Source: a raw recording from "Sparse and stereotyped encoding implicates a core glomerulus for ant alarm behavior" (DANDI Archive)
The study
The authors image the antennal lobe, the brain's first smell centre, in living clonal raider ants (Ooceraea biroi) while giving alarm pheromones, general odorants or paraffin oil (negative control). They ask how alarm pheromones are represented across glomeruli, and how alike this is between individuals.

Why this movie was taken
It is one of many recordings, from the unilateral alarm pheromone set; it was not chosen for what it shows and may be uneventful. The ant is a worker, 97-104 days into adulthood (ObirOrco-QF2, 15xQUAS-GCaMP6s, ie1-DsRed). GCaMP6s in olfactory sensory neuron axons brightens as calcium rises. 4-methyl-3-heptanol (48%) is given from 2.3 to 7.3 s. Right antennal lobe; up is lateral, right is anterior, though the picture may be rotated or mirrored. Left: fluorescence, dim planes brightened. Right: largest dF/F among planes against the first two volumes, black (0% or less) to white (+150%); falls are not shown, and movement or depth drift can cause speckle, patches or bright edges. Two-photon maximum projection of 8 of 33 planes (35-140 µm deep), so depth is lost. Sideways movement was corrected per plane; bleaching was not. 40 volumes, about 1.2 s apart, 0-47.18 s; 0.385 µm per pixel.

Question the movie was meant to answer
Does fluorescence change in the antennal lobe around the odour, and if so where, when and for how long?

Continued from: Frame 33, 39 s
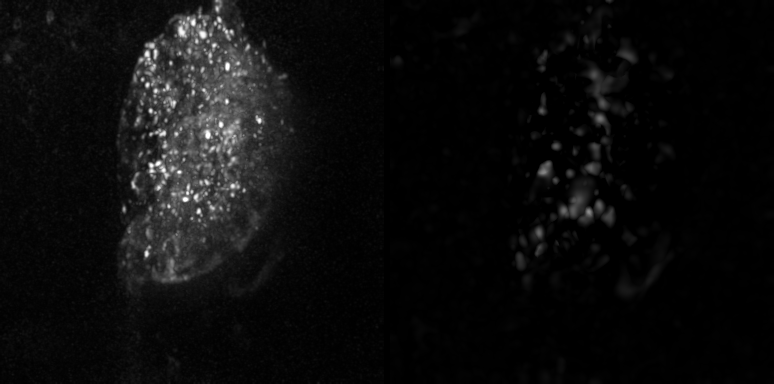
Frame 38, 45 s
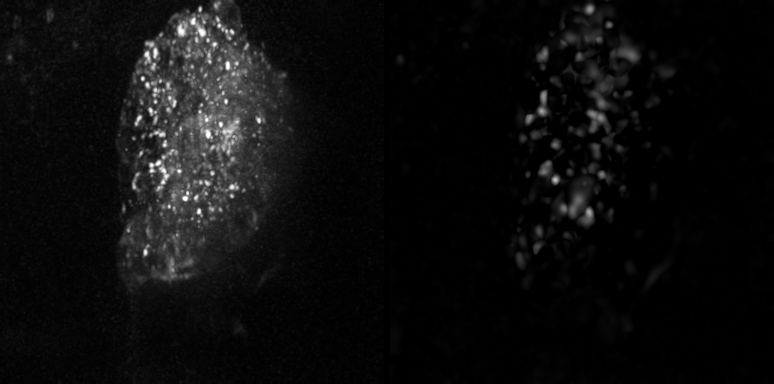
The ant's brain keeps moving through the imaged depths about 38 s after the nominal pulse end, and no new odour-locked response appears. The medial rim and rounded contours, sharp at 39 s, blur by 40 s and stay indistinct, while faint bodies and an arc beyond the medial end come and go. Speckle strengthens at 41 s, falls at 42 s and is widespread again at 45 s. The posterior-middle punctum flares in the same two volumes, so its changes are probably displacement rather than calcium entering one varicosity.

The mid-medial candidate dims at 40 s, rebrightens at 41 s and then stays elevated as a recognisable oval, so the dimming at 39 s was not the start of steady calcium clearance from its sensory terminals. This plateau still favours a lasting depth offset, without excluding lingering calcium.

A curved patch near the anterior-lateral margin becomes larger and brighter at 44-45 s. Spontaneous activity is possible, but the widespread speckle makes shifted tissue likelier.

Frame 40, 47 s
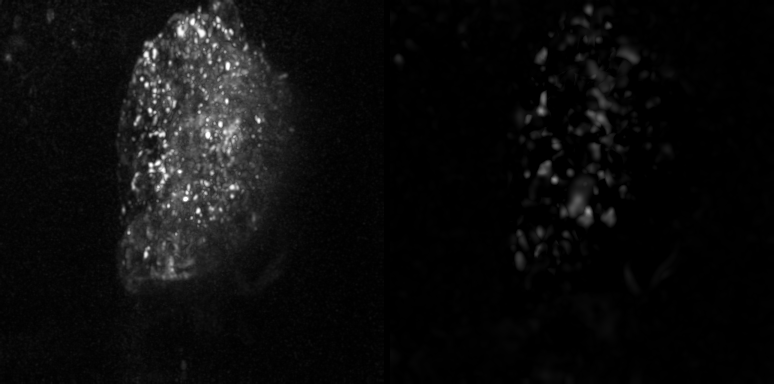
The ant's brain shifts again as the recording ends, about 40 s after the nominal pulse end, and the sensory axons show no new odour-locked response. Diffuse arcs beyond the medial end last only one volume, at 46 s, then two thin strands form a V outside the anterior-medial margin as the medial rim sharpens. Speckle weakens across the lobe in that last volume, and the curved anterior-lateral patch dims with it, which supports displaced tissue there rather than spontaneous firing. A compact patch just anterior to the puncta on the mid-medial candidate's edge brightens again at 47 s, having been stronger at 27-30 s, so it is probably tissue revisiting the imaged depths.

The anterior-middle glomerulus is at baseline, as it has been since about 33 s. Its rise at 8 s, peak at 18 s and return make it the one probable odour response here, with a weaker possible one near the anterior margin. The mid-medial candidate keeps its oval form to the end; 40 s without steady decay fits a lasting depth offset better than a response. The recording shows no broad activation, and weak or brief responses elsewhere could be hidden by the movement.

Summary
Olfactory sensory neurons carry odour signals from the ant's antenna to the antennal lobe. In insects generally, axons sharing a receptor converge on one glomerulus, and calcium entering their terminals brightens GCaMP6s. At rest, bright puncta fill most of the lobe, while its medial end is smoother. An anterior-middle glomerulus, at baseline in every volume to 7 s, begins to brighten at 8 s, just after the nominal pulse (2.3-7.3 s). It appears as a bright-rimmed unit some 10 µm across, peaks near 79% dF/F at 18 s, with dips at 11, 16 and 19 s when the brain shifts, then wanes to about 20% by 25 s and reaches baseline at about 33 s. A weaker patch near the anterior margin rises with it and declines slowly. A diffuse mid-medial area, faint from 5 s, steps up at 7 s and stays elevated to 47 s. Posterior-medial rings and arcs come and go. A strand and small bodies outside the lobe appear and vanish throughout, showing that the brain moves through the imaged depths, and most dF/F speckle probably reflects this.

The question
Yes, probably. The response is one anterior-middle glomerulus, from about 8 to 33 s, with a weaker possible one near the anterior margin. Its own fluorescence rises about 70% while the surrounding tissue does not, and neighbouring puncta stay in place as it fades, which movement alone would not readily produce. In this ant's other recording of the same odour, a glomerulus at the matching place also brightens first at 8.5 s, more strongly, and is nearly back by 47 s; two other ants given this odour show similarly late, long, local responses. Onset is usable to about one volume; amplitude and duration are less so, because movement modulates them. The mid-medial area is unlikely to be a response: it starts as speckle spreads through the lobe, does not decay, and has no clear counterpart in this ant's other recording. No volume shows broad activation, in line with published work in which only a few of about 500 glomeruli respond to alarm pheromones (PMC11265976). Weak or brief responses could be hidden, and without a paraffin oil comparison odour specificity is not shown.

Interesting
1. The response begins about 6 s after nominal onset and outlasts the nominal pulse by some 25 s. Slow vapour delivery, odour lingering at the antenna, prolonged receptor firing and slow indicator decay could each contribute. Measuring vapour at the antenna while recording from the antenna would separate these.

2. The responding glomerulus is brightest at its rim. Sensory axons penetrate the glomerular rim in hornets (PMC5469875), so the same arrangement is a reasonable guess here. Single-plane imaging of it with a structural label in the same axons would test this and remove the movement dips.

3. The mid-medial plateau is probably displaced tissue, though a real, lasting calcium rise is not excluded. Repeated odour and paraffin oil trials with three-dimensional registration would tell. The cause of the brain movement is unknown; muscle contraction or haemolymph pumping is a guess, and volumes 1.2 s apart could miss faster rhythms.

